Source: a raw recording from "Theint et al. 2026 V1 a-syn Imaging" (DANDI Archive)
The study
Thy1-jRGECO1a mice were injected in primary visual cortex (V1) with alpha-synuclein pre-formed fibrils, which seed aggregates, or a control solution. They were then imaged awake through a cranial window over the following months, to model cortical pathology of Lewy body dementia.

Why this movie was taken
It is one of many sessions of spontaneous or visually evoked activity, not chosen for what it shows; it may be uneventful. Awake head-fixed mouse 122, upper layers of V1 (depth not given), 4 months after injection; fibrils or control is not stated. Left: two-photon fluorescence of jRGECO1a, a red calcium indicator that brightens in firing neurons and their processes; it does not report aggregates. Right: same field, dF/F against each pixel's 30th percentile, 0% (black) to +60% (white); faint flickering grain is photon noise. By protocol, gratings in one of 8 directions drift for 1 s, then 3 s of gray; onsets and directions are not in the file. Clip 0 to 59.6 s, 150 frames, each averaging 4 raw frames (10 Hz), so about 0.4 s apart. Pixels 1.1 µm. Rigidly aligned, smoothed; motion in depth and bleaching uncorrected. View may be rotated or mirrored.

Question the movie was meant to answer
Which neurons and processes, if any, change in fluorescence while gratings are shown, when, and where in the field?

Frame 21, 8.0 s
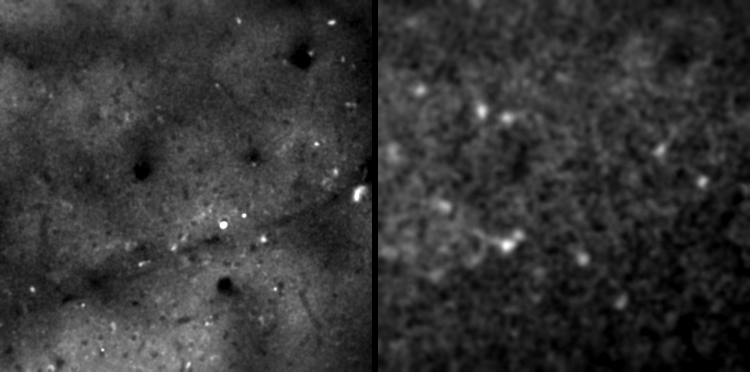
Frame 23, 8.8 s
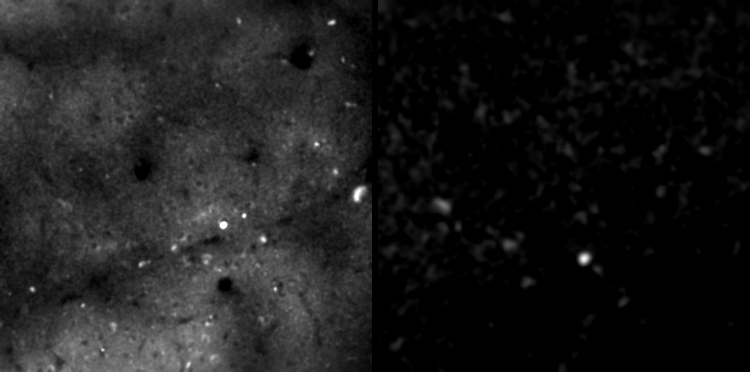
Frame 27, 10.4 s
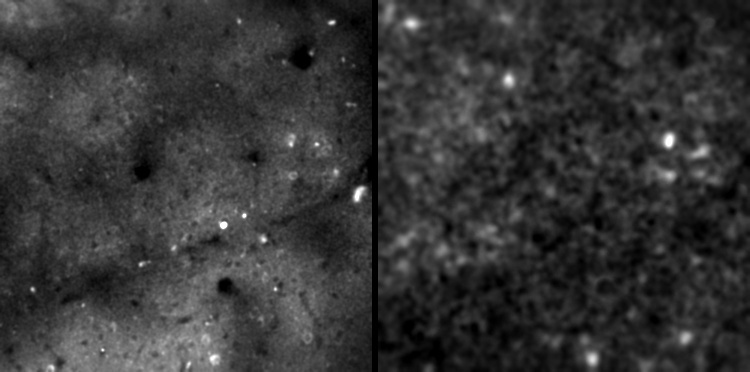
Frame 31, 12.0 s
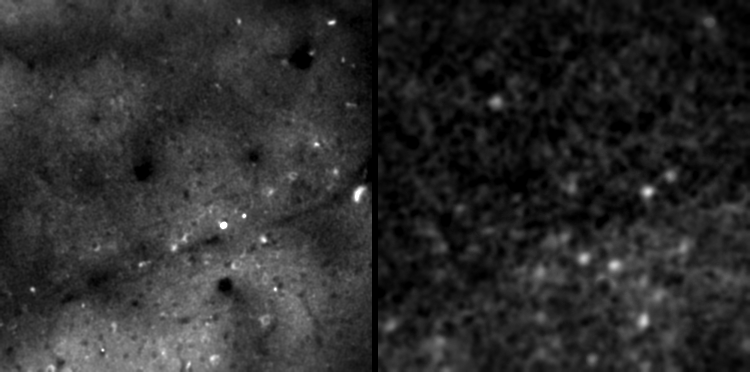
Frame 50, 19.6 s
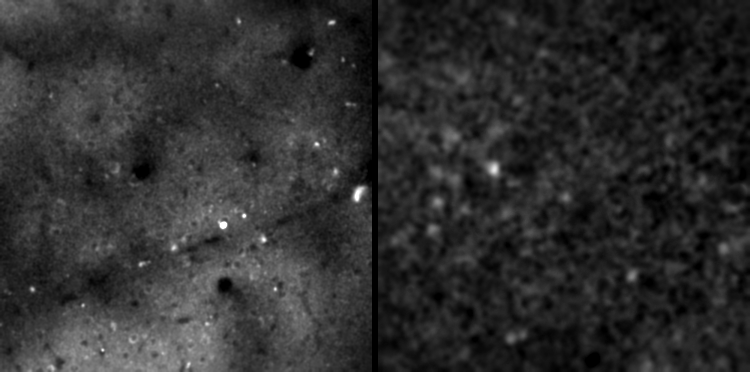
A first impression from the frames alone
The side of the vessel that is active repeats after 32 s, so the regional split may be specific to each grating. Seen: neuropil is raised below the vessel and low above it at 12.0 s and again at 44.0 s. At 20.4 s and again at 52.4 s the opposite holds, with the lower right dark. At 37.2 s the lower side is raised, and the earlier notes report the same at 5.2 s. These are three matches of either polarity at eight trials. One soma between the right-hand group and the vessel is also bright at both 12.0 and 44.0 s. The notes treated the split as regional input with no fixed cause. Inference: each drifting grating may sweep across the retinotopic map, or favour one patch, so the active side depends on direction and time in the trial. The match is imperfect: 17.2 s is dark everywhere, while 49.2 s is split.

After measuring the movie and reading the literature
Lower patch of visual cortex reactivates 32 s later
In one movie of an awake mouse shown moving stripes, background calcium signal varies partly separately on the two sides of a blood vessel, and its four strongest lower-side surges in the first 28 s all recurred 32 s later, possibly because the stripe sequence repeated.

Two tests this claim needs cannot be run or came out against it. Without stimulus times, activity cannot be averaged by direction; and the neuropil repeat appears in none of five other movies.

What is seen is a cortex that does not rise and fall as one sheet. Neuropil above and below an in-plane vessel shares most of its fluctuation (r = 0.73), but the difference between sides has an SD of 4.3% dF/F, over thirty times the 0.13% between interleaved patches. An unsupervised decomposition finds the same division along the vessel. Image shifts, relative motion of the halves and bright puncta do not follow it, and no frames are reused. It follows, modestly, the difference in soma activity (r = 0.37), so it is at least partly neural.

The first reader's three pairs exist but are unequal. The side difference has its highest autocorrelation beyond 4 s at 32.0 s (0.50; field mean 0.14). Removing the average trial leaves 0.34, p = 0.003, about 0.05 corrected for all trial lags, and it leans on one trial pair. The information lies mainly in lower-side surges: 5 of 5 strong frames of the first 28 s recur 32 s later (shuffle p = 0.0002, or 0.006 with only the second cycle shuffled). These are 4 events in 3 trials. In reverse only 5 of 14 strong second-cycle frames had a strong partner, so the two cycles are not copies. Upper-side dominance recurs little better than chance, because most trials begin with it; the 20.4/52.4 s pair is weak evidence.

Somata give partly independent evidence that 32 s is the stimulus cycle. Their patterns here are most alike at 32.0-32.4 s (z = 3.4), on both sides of the vessel. Mouse 408 agrees (2.8), the sister movie is weak (1.8), mouse 627 gives 0.5, and black-screen movies -1.7 and +1.8. A fixed order is likely in this movie, but inferred.

I therefore slightly favour (55%) direction-dependent drive to the lower patch, riding on larger regional fluctuations, over chance (40%). Retinotopic position or a stimulus edge could cause it; neither was tested. A sweep is unsupported, as the sides correlate best at zero lag. The vessel may sharpen a gradual gradient.

The source paper could not be opened. Visually driven, direction-informative neuropil patches in mouse V1 are known (PMC5519560). What is left as new is a field divided along a vessel with recurring one-sided surges, in one movie and under two cycles.

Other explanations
1. Chance recurrence in regional activity (about 40%). For: few events; corrected p about 0.05; asymmetric reverse test; regional components in every movie, black screen included (though PCA tends to return such components). Against: same lag as the soma repeat; survives removal of trial means.

2. Motion or focus (under 5%). Against: largest shift 0.26 px, r with D -0.08 and -0.02; regressing shifts and sharpness leaves 0.46 raw and 0.29 after trial averages are removed. Relative shift of the halves 0.03-0.05 px, r 0.11 and 0.02; ten bright puncta r -0.22 to +0.16. Weak points: shifts have lag-32 autocorrelation 0.24 and 0.32; relative shift 0.17 and 0.29; axial motion is not recorded.

3. Processing or light leak (under 3%). Averaging 4 frames, rigid alignment and one fixed contrast cannot make a sign-changing split at a vessel or a 32 s lag (inference). No frames are reused: largest frame-detail correlation 0.18, mean at lag 32 s 0.005. The right panel hides values below baseline, so I did not use it. The vessel-lumen leak check is weak, as the darkest lumen is near the clip floor. The excerpt does limit the claim: 59.6 of 150 s, under two cycles.

4. Arousal or running (contributes to D; no behaviour record). Does not predict 32 s.

5. Vessel as optical divider, sharpening a gradual gradient. Likely contributes to edge sharpness; does not explain timing. Mouse 408 also splits near a dark vessel-like band.

6. Border of V1 with another area. Not excluded; no map available.

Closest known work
PMC5519560 (opened passages) is nearest. Same: two-photon neuropil in mouse V1, drifting gratings, awake animals; neuropil is strongly visually driven and patches of 30-200 µm radius carry direction information; averaging across a field drops decoding to near chance, as here where D repeats but the field mean does not. Differs: OGB/GCaMP6s, layer 2/3, two directions, gradual decline with distance, no divided field in the passages read. Left as new: a field divided along a vessel, with one side's surges recurring, in one movie.

PMC10409754 (opened passages). Same: stimulus edges create regional orientation and direction preference in awake mouse. Differs: superior colliculus, not V1.

PMC9617970 (abstract only): coarse orientation bias and aperture edges in human V1 fMRI.

PMC8643497 (opened passages): alpha-synuclein cortical imaging; the matched passage uses neuropil only as a contamination correction.

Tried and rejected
- Motion, focus proxies, relative motion of halves: do not follow D.
- Reused frames: none.
- Field-mean repeat at 32 s: absent.
- Neuropil pattern repeat beyond the split in the main movie: absent, z = -0.3; the whole pattern gives z = 1.4, p = 0.08.
- Main neuropil component in other grating movies: z = -0.4, 0.8, 0.5; one-sided tests mostly null.
- Upper-side recurrence: no better than shuffled trials at most thresholds.
- Reverse test: 5 of 14.
- 16 s repeat: 0.25, p = 0.005 with trial means removed, but p = 0.0-0.12 across alignments and somata show none (z = -0.3); not claimed.
- Direction-dependent phase delay: not testable.

